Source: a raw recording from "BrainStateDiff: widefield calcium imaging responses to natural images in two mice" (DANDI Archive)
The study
Two three-month-old mice viewed 78 natural images, 80 trials each, during widefield calcium imaging. The data were released for modelling single-trial responses together with the ongoing activity before them.

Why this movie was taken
It is one sample of a large collection, with six randomly chosen trials from the female, mouse2; it was not picked for what it shows. Signal is pooled population activity, with no single cells; brain area, indicator and genotype are not stated. Left: a single trial. Right: mean of 7 other trials of the same image, same field and scale. Brightness is change from each trial's pre-image baseline, from -0.023 (black) to +0.117 (white), so zero is a dark grey; brighter means more calcium. Each trial has 28 frames, 0.024 s apart: 20 before the image and 8 from onset (about 0.19 s), so later activity is not seen. Images appear at 0.48, 1.15, 1.82, 2.50, 3.17 and 3.84 s (nos. 1, 10, 33, 71, 19, 15). Cuts at 0.67, 1.34, 2.02, 2.69 and 3.36 s are joins, not biology; trials are not in recording order. Clips are preprocessed, trimmed and enlarged; spatial scale is unknown and orientation may be rotated or mirrored.

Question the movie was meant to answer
Does calcium signal change after each image appears, where and how soon, and how does a single trial compare with the average, before and after onset?

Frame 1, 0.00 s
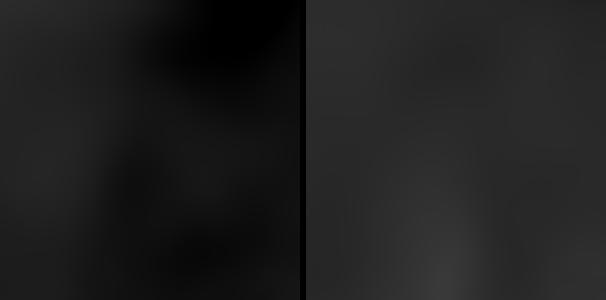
The signal comes from a sheet of mouse brain, probably cortex, in which many neurons and their intermingled axons and dendrites contribute to each point. When these cells fire, calcium enters through voltage-gated channels and binds the indicator, so brightness follows pooled activity with some lag and blurring. In mice generally, a picture reaches visual cortex through retina and thalamus within several tens of milliseconds, so the 0.19 s after onset should catch the start of a response but not its full course. That input arrives in a network that is already active, shaped by arousal, movement and recurrent circuits. The experiment asks how much of a single response reflects the image and how much this ongoing state.

No image has appeared yet; the first comes at 0.48 s, so these patterns cannot be evoked by it. In the single trial, the population sits below its own baseline across most of the field, most deeply in one corner, which suggests a broad, uneven lull in ongoing activity. The seven-trial mean stays near zero, with a faint rise toward one edge. Fluctuations not locked to image timing should cancel in this way, and seven trials probably leave some residue. Blood volume or pulsation could also contribute to the low signal.

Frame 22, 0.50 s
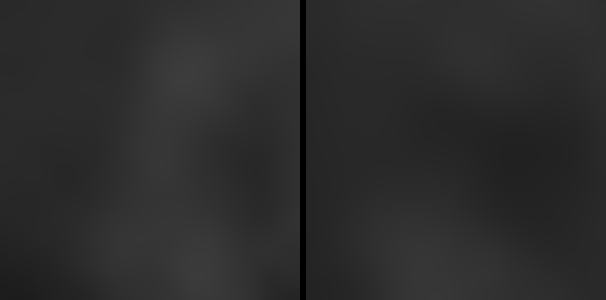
The network came out of its lull without any help from the image: in the single trial, pooled calcium returned to about baseline by 0.14 s and stood above it across much of the field by 0.43 s, including the corner that began lowest. Much of this is probably ongoing activity, from recurrent cortical and thalamic drive or a shift in arousal or movement. Each point is measured against the average of its own 20 pre-image frames, so a low start must be offset by later highs, and the swing is firmer evidence than the sign at any moment. Recovery within 0.2 s makes slow blood-volume change less likely as the main cause. However, a smaller ripple, shared by the whole field and repeating about every 0.1 s, rides on the climb. In other optical recordings the mouse heartbeat appears at about 10-12 Hz [PMC11343216], so pulsation probably supplies it.

The seven-trial mean stayed near zero with weak, shifting patches, so the swing was not shared at a fixed time.

The image has now been on for roughly 0.02 s, too short for retinal input to reach cortex and raise indicator signal. The single trial's partial fall since 0.43 s is therefore probably not evoked either, and the image arrives on a changing background.

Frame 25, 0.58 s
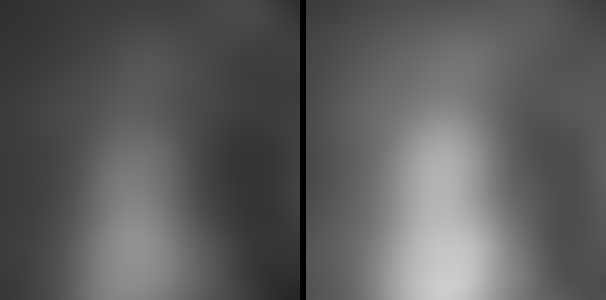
The visual input has now reached this tissue, and the population is responding. About 0.05 s after onset, pooled calcium starts to rise along one elongated band in both the single trial and the seven-trial mean, then climbs through 0.58 s without yet levelling off. The shared place and timing mark it as image-locked, unlike the earlier swing. The delay fits retina-to-thalamus-to-cortex transmission in mice, so the band is probably part of a visual area, with thalamic drive amplified by local excitatory neurons.

Weaker rises follow across much of the surrounding field, clearest in the mean, while a strip beside the band lags. Horizontal and inter-area connections could recruit these neurons, though scattered light also blurs the band outward.

The single trial peaks near 0.06, against about 0.09 for the mean. Its surround was still sinking as the band first rose, so a falling background may subtract from the response, or the network may be less excitable; one trial cannot separate these.

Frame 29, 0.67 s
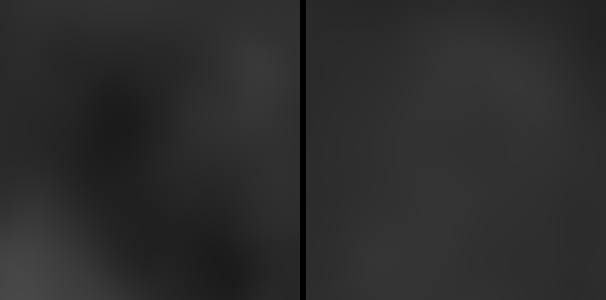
The evoked response crested about 0.12 s after onset in the single trial and at 0.12-0.14 s in the mean. By 0.65 s the band had lost about a fifth of its signal over two frames in the single trial (0.065 to 0.052), and less than a tenth in the mean. Firing probably falls after the initial volley through adaptation, synaptic depression and recruited inhibition, so calcium clearance overtakes entry. The fall is seen for only one or two frames, so its course is unknown.

Activity also spread along the band. In the single trial, a separate focus appeared at the band's far end by 0.60 s and faded less than the main zone; the mean gained there until 0.62 s without a distinct focus. This could be later recruitment of a neighbouring visual area or another part of the retinotopic map. The lagging strip also filled in partly in the mean, consistent with lateral spread.

At 0.67 s another trial begins, so the sudden darkness is not recovery. Before image 10, its population is again uneven, raised in one corner and below baseline elsewhere, while the mean stays near zero.

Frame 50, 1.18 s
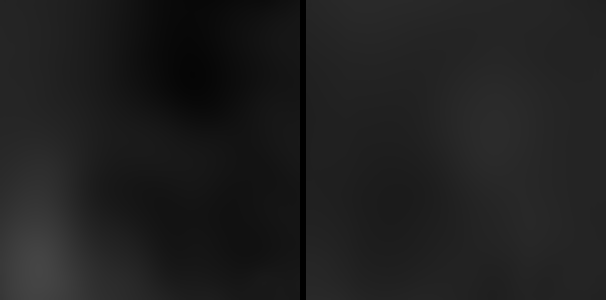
The ongoing activity now runs the other way: instead of climbing out of a lull before the image, most of this population slides into one. In the single trial, pooled calcium rises above baseline across much of the field by 0.77 s, then drains unevenly until most of the tissue sits below baseline at 1.03 s; after a brief partial rebound it sinks again by 1.13 s. Excitatory drive is probably being withdrawn as indicator calcium clears, while the quick rebounds of about 0.1 s are shared by most of the field and could be pulsation.

One corner swings against the rest. It starts high, falls below baseline by 0.79 s, touches it again at 0.86 s, sinks to about -0.01 at 0.96-0.98 s, and is high again from 1.08 s, before the image. Its neurons probably belong to a partly separate network with its own inputs, though uneven blood-volume effects could contribute.

The seven-trial mean shows only weak, shifting dips, so neither swing is locked to image timing. Image 10 has been on for about 0.03 s, shorter than the delay seen for image 1. The deepening low is therefore probably spontaneous, and any response must start from below baseline.

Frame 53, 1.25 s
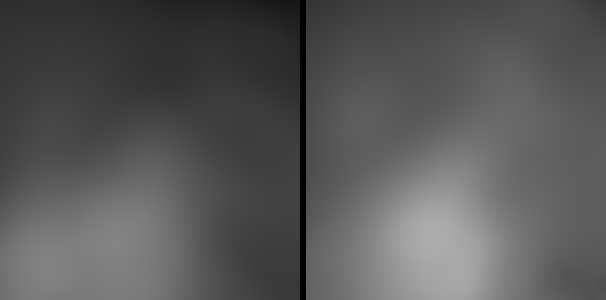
Image 10 is now driving this population out of its spontaneous low. The rise begins at 1.20 s, about 0.05 s after onset, in both the single trial and the mean. That matches image 1's delay and supports a fixed retina-thalamus-cortex route. The responding zone first lights near one edge, then extends inward toward the field's middle by 1.25 s, probably as neighbouring parts of the map are recruited.

In the single trial this zone reaches only about 0.05, against 0.07 in the mean. Both zones were equally low just before the rise, near -0.005, so the single trial's gain is truly smaller (roughly 0.05 against 0.07) and a lower start does not explain it. The surrounding tissue also gains less than in the mean, most clearly toward the far corners. Fewer neurons may have been recruited, through weaker drive or reduced excitability, or ongoing drive may still have been falling during the response. The already active corner merges with the response, so its brightness partly carries over pre-image calcium.

The mean is still climbing steeply; the single trial is slowing.

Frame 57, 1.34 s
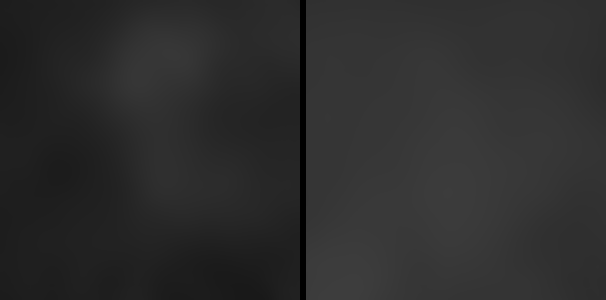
Image 10's response passes its crest in the average about 0.14 s after onset, the same timing as image 1, peaking near 0.09 and easing slightly by 1.32 s. In the single trial the main zone levels off earlier, by 1.25 s, near 0.045, only about 0.10 s after onset. Its drive may be weaker or inhibition may overtake it sooner, though falling ongoing activity could also cap it.

As the zone stalls, the active corner beside it keeps gaining calcium until 1.30 s. The same corner rises late in the mean too, so this gain is probably image-evoked on top of the carry-over noted earlier, perhaps recruitment of a neighbouring area. Meanwhile, a strip bordering the zone and the opposite corner sink in the single trial but not in the mean. This suggests the spontaneous decline continues there during the response, although local inhibition could contribute in the strip.

At 1.34 s a new trial begins, before image 33: its population lies mostly below baseline, while the mean starts slightly above it across the whole field, at about 0.006.

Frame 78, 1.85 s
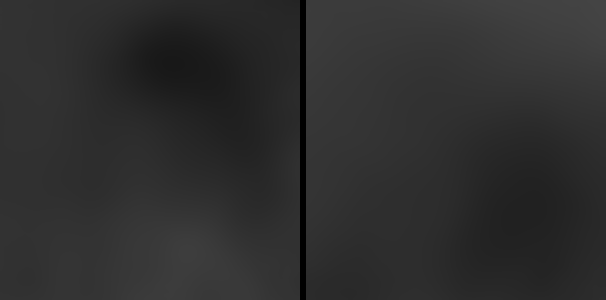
Ongoing activity combines a swing of the whole field with local changes. In the single trial, the population hovers near baseline, sinks almost everywhere by 1.51 s, when the field averages about -0.009, and climbs to slightly above baseline by 1.63-1.70 s. Local networks ride on this: one patch off the field's centre goes from about -0.016 to above 0.01, while a separate focus that began slightly raised sinks with the field, regains baseline only briefly, then falls again and stays low through 1.85 s. Faster wobbles under 0.1 s apart are shared by nearly all the tissue, so pulsation or movement probably adds to them.

The seven-trial mean is less quiet than before image 1: it falls from about 0.006 to a low at 1.44 s, rises along an arc at 1.56 s, is low again at 1.68 s, and recovers by 1.80 s, with one corner near 0.015. Peaks about 0.23 s apart would fit a 4-5 Hz rhythm; rhythms near 5 Hz are known in awake mouse visual cortex [PMC8018737], but two cycles, or a few trials with large fluctuations, cannot establish one. The mean is therefore an imperfect zero here.

Image 33 has been on for about 0.03 s, shorter than the earlier delays, and neither side shows a clear response.

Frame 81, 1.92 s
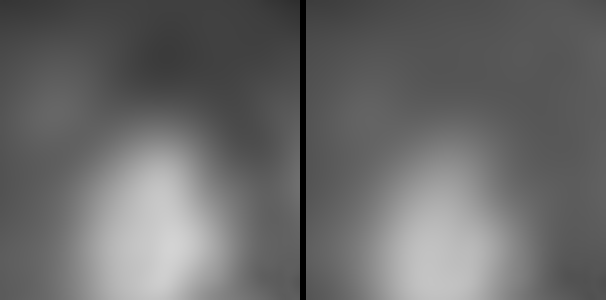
Image 33 now recruits the visual population, and this single trial responds at least as strongly as the average. Calcium rises by 1.87 s, about 0.05 s after onset, on both sides. That is the third image with this delay, as expected if a fast feedforward thalamic volley starts the response. The zone strengthens near one edge and extends inward, and is still climbing at 1.92 s.

The zone reaches about 0.09 in the single trial and 0.08 in the mean, but it began slightly higher, so both gain roughly 0.08. The low focus outside it also gains only about as much as the mean does there, and stays dark. Both fit ongoing activity acting as a local offset, with no clear change in gain here.

A weaker, separate focus emerges by 1.90 s, fainter in the mean, probably another visual area or map region driven directly or through cortical connections. The mean's pre-image low also fills in, so recruitment is broad, though scattered light may contribute.

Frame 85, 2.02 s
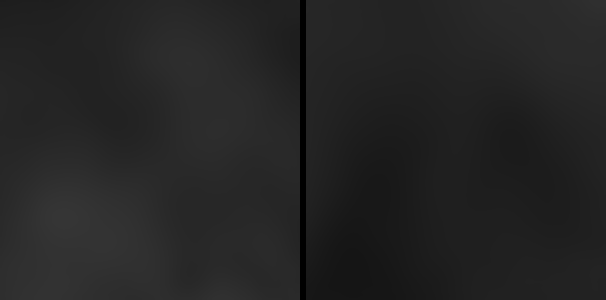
The response to image 33 crests about 0.12 s after onset in this single trial, near 0.105, then falls in two successive frames to about 0.09 by 1.99 s. The average peaks slightly lower, near 0.10, holds until about 1.97 s and eases only slightly. The timing resembles that for images 1 and 10, so adaptation and recruited inhibition probably end the first volley on a similar schedule. Averaging trials with slightly different peak times could also flatten the mean's crest.

The surrounding populations now diverge. In the mean they keep gaining calcium as the zone stalls, as expected from slower lateral or inter-area recruitment. In the single trial the surround, including the separate focus, turns down with the zone. A constant offset, as I suggested earlier, no longer suffices: ongoing drive may be falling, or later recurrent spread may be weaker.

At 2.02 s a new trial begins, before image 71. Its population sits near baseline with one slightly raised patch, while the mean is mostly below zero.

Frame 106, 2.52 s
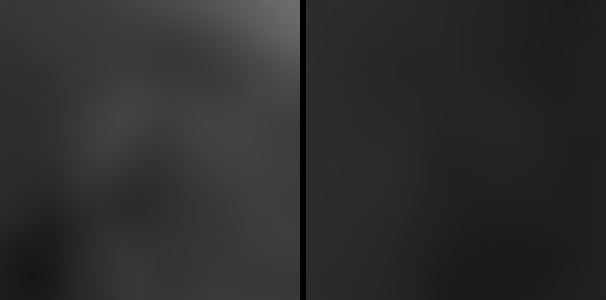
Ongoing activity swings in opposite directions at two corners of this tissue before image 71. In the single trial, one corner's population starts slightly raised, reaches about +0.01 at 2.26 s and is still above baseline at 2.35 s. It then collapses to the bottom of the displayed range by 2.45 s and has partly recovered by 2.52 s. The opposite corner is low from 2.18 to 2.30 s, rises by 2.35 s, dips, then climbs to roughly 0.035, while most tissue between them ends above baseline. Excitatory drive is probably shifting between partly separate networks. Most of the collapse takes only about 0.05 s, though, which is fast for indicator calcium to clear, so movement or edge processing could exaggerate it.

The whole field also rises and falls together about every 0.1 s. This matches the 10-12 Hz mouse heartbeat known from other optical recordings [PMC11343216], so it is probably pulsation and not firing.

The seven-trial mean goes from below zero to slightly above and below again, without either corner swing, so these changes are not time-locked. Image 71 has been on for only about 0.02 s, less than the 0.05 s delay seen before. The rising corner is therefore probably spontaneous, despite its timing.

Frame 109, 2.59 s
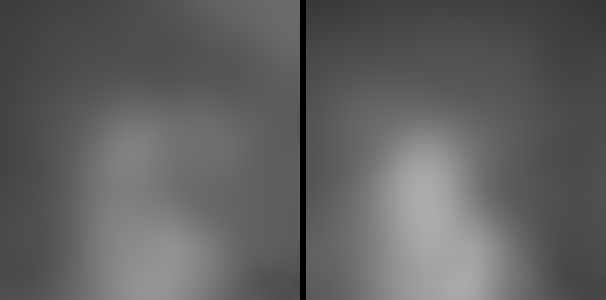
Image 71 drives the visual population about 0.05 s after onset, the same delay as for the other images, with calcium rising on both sides by 2.54 s. The response starts near one edge and builds inward, as before.

This trial begins slightly ahead of the average but then slows. By 2.59 s its zone reaches only about 0.058, against 0.07 and still climbing in the mean. Since it started higher, its gain is clearly smaller (roughly 0.05 versus 0.075), so an added offset cannot explain the difference. Higher ongoing activity may leave less room for recruitment, through inhibition or already depressed synapses, or drive may simply be weaker. The shortfall is greatest in the inner part, where the mean's strongest focus is matched only by a weaker focus farther in, with a faint side branch.

The raised corner stays near 0.035 while the mean gains there, probably because spontaneous decline cancels the response. The collapsed corner fills in, mixing continued recovery with evoked activity.

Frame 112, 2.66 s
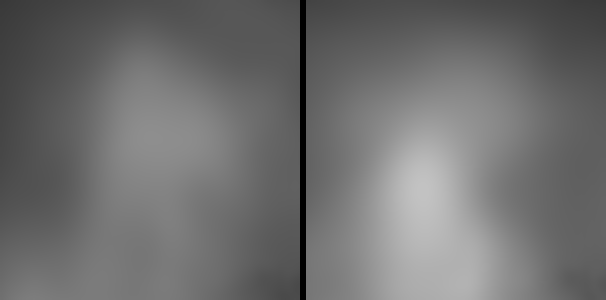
The single trial's response to image 71 crests at 0.12-0.14 s after onset, on the usual schedule, but then decays by region. Its population gains calcium once more by 2.62 s, so the slowing I described was brief, and reaches about 0.065 against 0.085 in the mean. The part near the edge, first to respond, falls to about 0.045 by 2.66 s, while the inner focus and its side branch fade less, merge and extend farther inward. Adaptation or recruited inhibition probably ends the early volley while recurrent or inter-area input sustains later-recruited neurons.

The mean barely drops from its crest and its surround keeps gaining, including an inner arc, so late inward recruitment is shared. The single trial's broad drop between the last two frames is not. It is fast for indicator clearance, about as large as the biggest falls in this trial's pre-image ripple, and comes when a cycle of about 0.1 s would next turn down. Pulsation therefore probably explains part of it, with falling ongoing drive as another possibility.

The previously raised corner fades, supporting a spontaneous decline there. Another corner rises late on both sides; it slips in the single trial's last frame but less than the zone does, so its gain is probably partly evoked.

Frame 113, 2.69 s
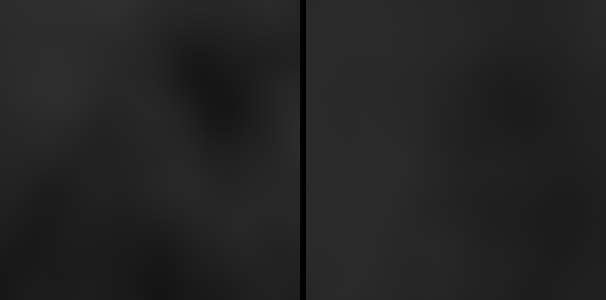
This population is at rest, in a new trial 0.48 s before image 19, so the vanished response to image 71 marks a join between trials and says nothing about how calcium recovers.

Ongoing activity is again uneven but modest. In the single trial most tissue sits near or slightly below baseline, with two deeper lows of about -0.01. One lies in the inner field. The other lies near the edge where earlier responses began, so local neurons there may be firing less than in the rest of this trial's pre-image period.

The seven-trial mean is near zero to slightly below, with a shallower dip at nearly the same inner site. A shared low could mean that this network tends to be quiet at this time before an image, perhaps through a slow rhythm or lingering effects of an earlier stimulus. However, seven trials can leave such a residue by chance, and a single frame cannot decide.

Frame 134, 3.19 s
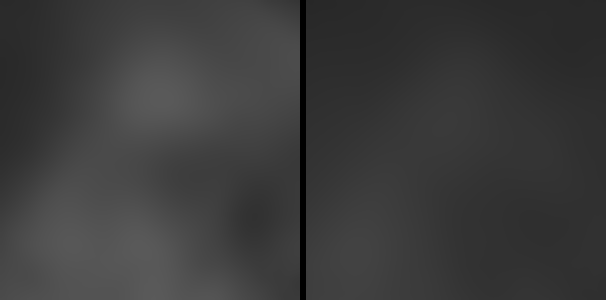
This population climbs out of a lull into an active state before image 19 can act on it. In the single trial, pooled calcium stays slightly low, with brief returns toward baseline, until about 2.98 s. By 3.02 s the field is just above baseline and the inner low of my last note has become a weak raised focus. The fastest gain comes between 3.05 and 3.12 s, carrying the edge region where responses usually begin to about 0.025; it then dips to about 0.017 and has risen again by 3.19 s. Recurrent or thalamic drive, or a rise in arousal, could produce the climb; one inner-field patch stays near baseline for much of it, so recruitment is uneven. The brief rises and dips, roughly 0.1 s apart and shared across the field, are probably mostly pulsation or movement.

The seven-trial mean swings too, more than before earlier images: down to about -0.02 at 2.86 s, up to about 0.018 at 3.00-3.02 s, then roughly halfway back. A slow rhythm partly aligned across trials fits, but so do one or two very large trials. The single trial rises later and stays up, so it does not simply follow the mean.

Image 19 has been on for about 0.02 s, so this trial's response will start from a raised background.

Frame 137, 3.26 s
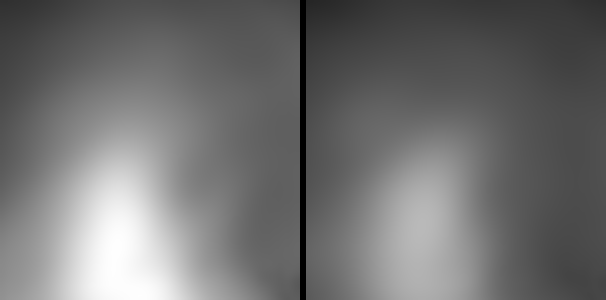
Image 19 drives the strongest response so far, and in this trial it is more than the raised background added on. Calcium rises on both sides by 3.22 s, again about 0.05 s after onset. By 3.26 s the single trial's zone approaches the top of the displayed range, against about 0.075 in the mean. It began only about 0.015 higher, so it gained at least 0.09 versus roughly 0.065; clipping may hide more.

The inner focus that was active before onset gains only about 0.02, nearly the same as the mean there, and loses its distinctness. The excess lies in the visually driven zone and, more weakly, in its flanks. That makes a uniform field-wide signal or simple offset unlikely. Arousal may have made these neurons more excitable, though continuing spontaneous drive there could contribute, particularly to the steep first step.

Image 71 also met raised activity but gained less than average, so local calcium level alone does not predict response size; the type of ongoing state probably matters.

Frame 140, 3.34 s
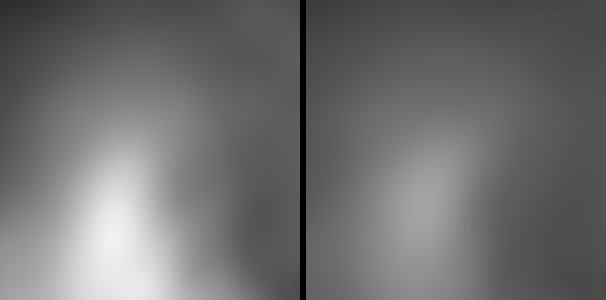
The response to image 19 crests about 0.12 s after onset on both sides, then starts to fall, so a larger response did not take longer to peak. The average reaches about 0.087 at 3.29 s and drops to about 0.066 by 3.34 s, steeper than the averages for earlier images. Adaptation and recruited inhibition probably end the volley, but this average was already swinging before onset, so a falling leftover fluctuation may add to the drop.

The single trial exceeds the displayed range at its crest, which hides its true peak and early decay; by 3.34 s its zone is near 0.11, still far above average. The excess therefore outlasts the steep first step, fitting stronger drive or excitability, though slow indicator clearance would also prolong it.

In the average, the part near the edge fades while a faint inner extension and the inner surround largely keep their gains, as with image 71. In the single trial, the neighbouring corner also holds as the zone narrows, probably reflecting later recruitment.

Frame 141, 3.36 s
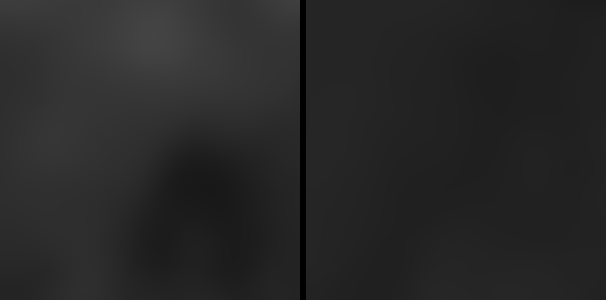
The population is in ongoing activity again, at the start of a new trial 0.48 s before image 15. The loss of image 19's response marks a join and does not show calcium recovering.

The single trial's tissue is split. Neurons far from the usual response zone sit modestly above baseline, with a focus near 0.015, while an arch-shaped region beside that zone falls to about -0.01. The main responding zone itself lies near baseline, apart from its border with the low. The arch covers one flank of the zone, tissue that gained calcium with image 19, so it probably belongs to visually driven or neighbouring cortex with less excitatory drive at this moment, though uneven blood volume could contribute.

The seven-trial mean is almost uniform at about -0.005 and shows no arch, so this pattern is not shared at a fixed time. Its slight, widespread low resembles the starts of trials for images 71 and 19. That could reflect slow pre-image drift or chance residue. One frame cannot show whether the arch is deepening or recovering.

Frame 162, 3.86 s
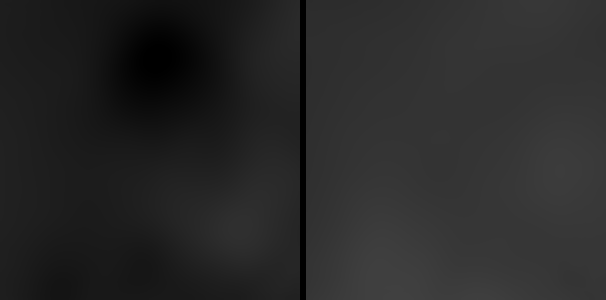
The ongoing activity in this population reverses before image 15 can act on it. In the single trial, the arch-shaped low first deepens into one patch of about -0.014 at 3.46 s, then fills in, so that by 3.60 s a focus near 0.01 stands where its top had been. The far focus peaks near 0.02 at 3.48 s, is still raised at 3.58 s, and fades to about baseline by 3.65 s. It then collapses to the bottom of the displayed range by 3.74 s and stays there, with its core shrinking by 3.86 s. Most other tissue also sinks after 3.65 s, while the site of the deepest arch low stays near or slightly above baseline. Excitatory drive probably shifts between partly separate networks as overall drive wanes. A fall of more than 0.02 in about 0.1 s is fast for indicator clearance, though, so movement or blood volume could add to the collapse.

The seven-trial mean instead drifts from about -0.005 to roughly 0.005-0.01, without the reversal. Baseline subtraction makes a low start require later highs, so this drift is weak evidence of anticipation. Image 15 has been on for about 0.02 s, too briefly for a response, which will start from a mostly low background in this trial.

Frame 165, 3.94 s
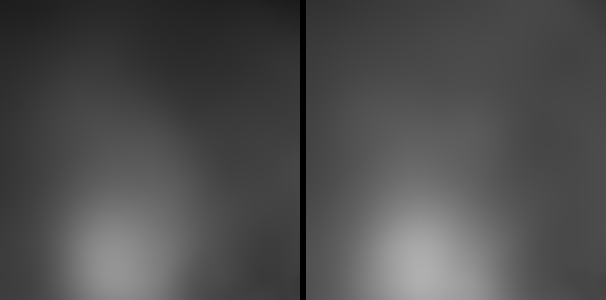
Image 15 lifts this population out of its spontaneous low, and the visually driven zone gains about as much as average. Calcium rises on both sides by 3.89 s, so all six images share the delay of roughly 0.05 s, as expected from a common feedforward route. By 3.94 s the zone reaches about 0.058 in the single trial and 0.073 in the mean, but it began near -0.01 rather than +0.01, giving gains of roughly 0.07 and 0.06. The low state therefore acts mainly as an offset here, with no sign that these neurons became less excitable. Both rises are steepest between 3.89 and 3.91 s.

The inner surround gains more in the single trial, probably through lateral recruitment plus returning ongoing drive. Along the edge, shoulders beside the zone are dimmer than in the mean but gain nearly the same, so there too the difference is mostly the low start.

The collapsed focus refills by more than the mean gains there, so continued spontaneous recovery probably adds to any evoked activity.

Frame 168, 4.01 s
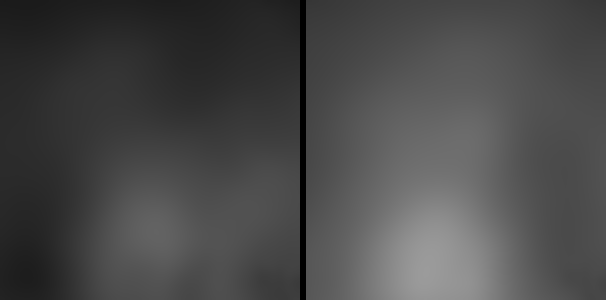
The response to image 15 crests about 0.12 s after onset, near 0.065 in the single trial and 0.08 in the mean, but this trial then loses it far faster. By 4.01 s its zone has fallen to about 0.02, with at most 0.03 left in a focus farther inward, against 0.062 in the mean. My offset reading therefore holds only for the rise. Adaptation and recruited inhibition probably end the volley in both, while returning low-state drive may cut this one short. Losing about two-thirds within 0.05 s is fast for indicator clearance, and the far surround drops too, by about 0.012, so movement or another field-wide signal probably contributes. The drop exceeds this trial's pre-image ripple, so pulsation alone looks too small.

The loss is uneven: neurons near the edge and in the adjoining corner fall most, the corner to below baseline, leaving the inner focus and a side region that fades less. The mean's inner surround instead holds its gains.

Across all six images, timing is consistent, while size, spread and decay vary with the trial. Six samples cannot establish how ongoing state sets them.

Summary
Visual input travels through retina and thalamus into a cortical-like network that is already active, and indicator calcium reports pooled firing there with some lag. Before each image, single-trial activity wandered: it climbed out of a lull (0-0.43 s), sank into one (0.77-1.13 s), swung oppositely at two corners (2.26-2.52 s), rose broadly (3.05-3.12 s) and collapsed at a far focus (3.65-3.74 s). Every single trial also carried a field-wide ripple of about 10-12 Hz, probably heartbeat [PMC11343216]. The averages usually stayed much flatter, but swung clearly before images 33 and 19.

Each image then drove one zone about 0.05 s after onset, probably a visual area excited by thalamic input and amplified locally. Calcium spread inward and into the surround, and the zone usually crested 0.12-0.14 s after onset (0.10 s in image 10's single trial), then eased, probably through adaptation and recruited inhibition. Single-trial responses ranged from about 0.05 (image 10) to beyond the displayed range (image 19, 3.29 s). Image 15's response fell by two-thirds by 4.01 s, while its average largely held. Joins hide all later recovery.

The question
The movie answers where and how soon clearly. Calcium rises after all six images, strongest in one zone at an edge and weaker around it, first at 0.53, 1.20, 1.87, 2.54, 3.22 and 3.89 s on both sides.

The single-trial comparison is answered only partly. Before onset, single trials usually fluctuate more than averages (0.00, 2.52 s). Afterwards they share place and timing but differ in size, spread and decay: below average at 1.25 s despite an equal start in the zone, above at 3.26 s, fading faster at 4.01 s. In other mice, ongoing fluctuations mainly add to visual responses [PMC6510533]. Here the rises to images 33 and 15 fit an offset, but the smaller gains for images 1, 10 and 71 and the larger one for 19 do not follow from the level just before the rise. Six trials, against means of only seven, cannot show that ongoing state causes these differences, and later responses are unseen.

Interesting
1. Crest time varied by only a frame within this clip, even for image 19. Recruited inhibition may scale with drive and end the volley on a nearly fixed schedule. Low confidence: sampling is 0.024 s, the crest is clipped, and in twelve further trials from this mouse the largest gains crested a frame or two later. Test by varying contrast while recording or suppressing inhibitory neurons.

2. Raised activity preceded both a small gain (image 71) and a large one (image 19), and across eighteen trials from this mouse the starting level did not clearly predict gain. The kind of state, such as arousal versus local spontaneous drive, may matter more than calcium level. Low confidence, because the images differ too. Test across all 80 trials per image, with pupil and running measurements.

3. Inner tissue often held its calcium while the edge faded (2.66, 3.34, 4.01 s). Later recurrent or inter-area input could sustain it. Low to moderate confidence, since this varied, and some field-wide drops were fast enough to suggest pulsation or movement. Test with retinotopic mapping, a calcium-independent reference channel, and local silencing of the early zone.

